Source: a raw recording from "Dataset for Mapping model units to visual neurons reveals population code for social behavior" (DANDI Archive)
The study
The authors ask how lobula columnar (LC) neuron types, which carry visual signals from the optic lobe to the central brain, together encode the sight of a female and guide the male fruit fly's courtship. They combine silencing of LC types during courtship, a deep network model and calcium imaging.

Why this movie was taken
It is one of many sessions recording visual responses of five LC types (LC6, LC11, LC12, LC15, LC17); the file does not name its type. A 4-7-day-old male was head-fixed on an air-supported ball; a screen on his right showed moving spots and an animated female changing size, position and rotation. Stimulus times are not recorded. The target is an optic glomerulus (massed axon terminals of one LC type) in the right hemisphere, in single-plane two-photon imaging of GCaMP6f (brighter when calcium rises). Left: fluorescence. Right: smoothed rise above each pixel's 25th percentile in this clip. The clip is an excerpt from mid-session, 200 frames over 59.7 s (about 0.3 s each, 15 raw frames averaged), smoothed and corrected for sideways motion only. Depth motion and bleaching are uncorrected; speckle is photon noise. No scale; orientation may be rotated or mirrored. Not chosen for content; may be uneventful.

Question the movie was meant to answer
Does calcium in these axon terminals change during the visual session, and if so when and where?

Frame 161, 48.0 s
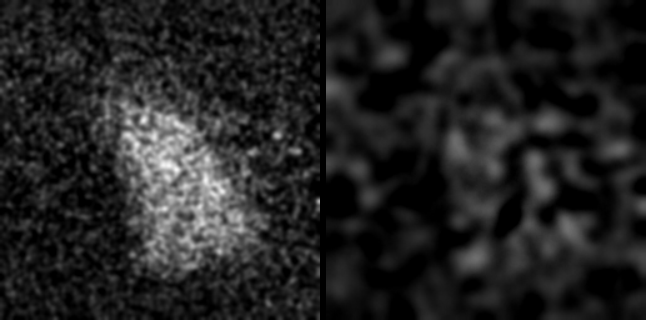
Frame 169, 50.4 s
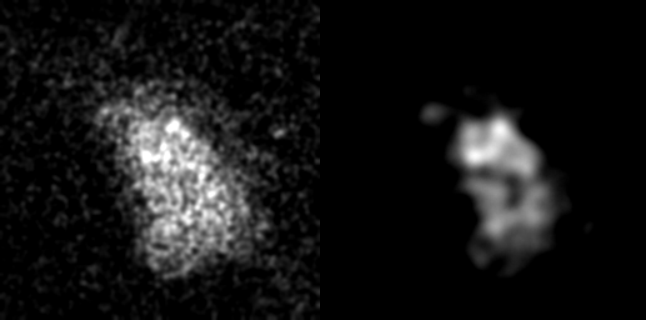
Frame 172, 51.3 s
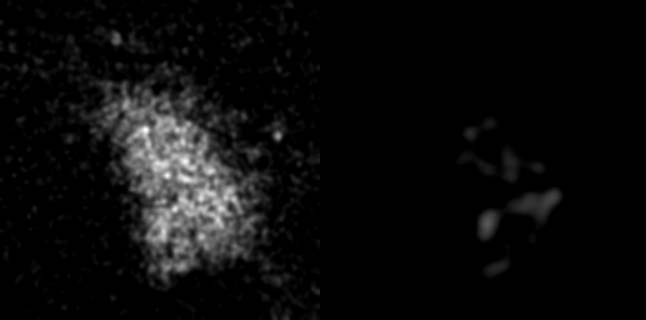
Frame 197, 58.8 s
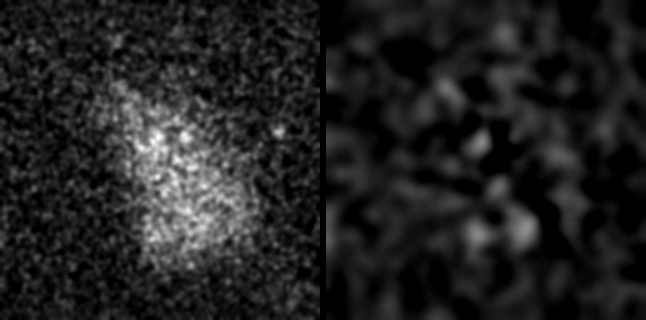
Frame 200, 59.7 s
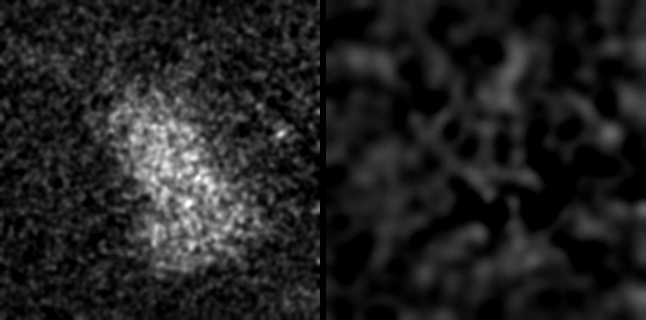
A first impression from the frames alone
The only convincing shared calcium rise in the LC terminals. Frames: both lobes rise by about 15% over the surroundings at 50.1 s and about a third at 50.4 s, then return near baseline by 52.2 s. The outline is kept and the surroundings get darker, so added background cannot produce it. Established: driven terminals admit calcium through voltage-gated channels, which brightens GCaMP6f. Inference: many axons of one LC type were recruited together, once in a minute, so the effective stimulus or the permissive state was rare. One event cannot separate a visual trigger from a state change.

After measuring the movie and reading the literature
Visual terminals brighten as the screen goes dark
The one large calcium rise in these fly visual nerve endings starts as the image background darkens for about two seconds, most likely because a large growing black disc on the screen cut the stray light reaching the detector, so the rise is probably an ordinary visual response, although no stimulus record was available to prove it.

The decisive test, aligning the rise to the stimulus log or to a calcium-insensitive marker, could not be run. What follows about cause is inference.

What is seen: these terminals brighten strongly once in a minute. After background correction the glomerulus rises 38% at 50.4 s, equally in both lobes, against 3% noise, and returns by 52.2 s. It rises 14% uncorrected, keeps its shape and position, and exceeds all 145 comparison windows. A smaller shared rise of 14% occurs at 24.6 s. The observation stands.

The first reader used the darker surroundings only to dismiss added background. They are the main clue. Light falls in all corners over about three frames, stays low, and returns within about a frame, lasting roughly 2 s. Tissue calcium cannot do this, and a loss of laser power or gain would dim the glomerulus too. Four of the five other flies show similar blackouts. Over 8 dips in 5 flies the mean rise is 26.5% against 6.8% at shifted times (p = 0.0002), and the result holds without the main movie. I infer that screen light reaches the detector and that the blackouts are large black stimuli.

The Methods list such stimuli. The main event's light curve fits a spot enlarging at 80 or 40 deg/s better than a loom or a step. Calcium peaks during the fitted growth and decays in continued darkness, which favours growth or its onset, but dimming alone remains possible, as LC6 and LC16 respond moderately to it.

Evidence against a general rule: only 4 of 8 dips stand out singly and 3 of 8 are at chance. Four of 8 peak 1.5-1.8 s after dark onset rather than at once. Rises of 20% or more occur without blackouts in 4 of 6 movies. other6's rise may be partly motion, because a control structure jumps with it, and other4 and other5 drift. In the main fly a shallower dip about 6 s later evoked nothing.

Processing: clipping at black makes the right panel's surround look empty and hides part of the background fall, but it cannot create the 14% uncorrected rise. Averaging 15 raw frames blurs onset to 0.3 s. The one-minute excerpt makes 'once' a statement about this clip only, so it is not evidence of rarity.

So the recruitment of many axons is a reasonable inference, while 'rare state or trigger' is not needed. A large dark stimulus is 88% likely. Averaged responses of this kind are in the source paper (Fig. 2c and 2f captions) and loom responses are long known. The finding is real but ordinary.

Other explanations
1. Spontaneous or state-driven burst that happened to meet a stimulus: about 7%. Against: the cross-fly timing test. For: rises without blackouts in 4 of 6 movies, and the shallow second dip here without a response. State may also scale a visual response. 2. Response to dimming without expansion: about 25% within the visual explanation, not separable here; a luminance-matched darkening gives moderate responses in LC6 and LC16. 3. Subtraction, clipping or display artefact: about 2%. The uncorrected rise is 14%; clipping understates the background fall, so the simple subtraction understates the rise; the correction leaves -3 to +4% in the second dip. 4. Gain, laser or shutter change: about 1%; the glomerulus would dim too. 5. Depth motion: about 2%; shape, area and centroid unchanged. The only nearby control, a small bright spot, was too noisy to use (mean 71, SD 21 grey levels).

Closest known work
Nearest opened: PMC11136655 (Cowley et al.): same recordings and stimuli, averaged responses to enlarging spots; differs in using the stimulus times. PMC5293491 (Wu et al. 2016, passages opened): LC6 and LC16 respond to dark looming discs and moderately to matched darkening, LC11 not to loom; differs in slower looms and known types. PMC9651947 (Turner et al. 2022, passages opened): many glomeruli respond to loom, with trial-to-trial shared gain; differs in pan-glomerulus imaging. Not opened, abstract only: PMC7744102 (LC6 looming; glomerulus without obvious retinotopy) and PMC7515906 (filters for combined two-photon imaging and projection). Left as new: only the practical point that the background light can time large dark stimuli in these unlogged files.

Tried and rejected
A 10-s repeat in frames 62-166, expected for a female sequence shown three times: no positive correlation at lags 33 or 67, so that stretch is not identified. Loom or step for the main event: poorer fits. Second dip: its time course fits a linear 80 or 40 deg/s spot, but at a third of the depth, so it matches no listed stimulus cleanly. other3's dips and other5's first dip are not fitted well by any model. Expansion as the general driver: not supported, since 4 of 8 dips peak 1.5-1.8 s after dark onset. other6 as a clean replicate: weakened by its control arc. Saturation and duplicate frames: none that matter (at most 1.6% saturated glomerulus pixels).

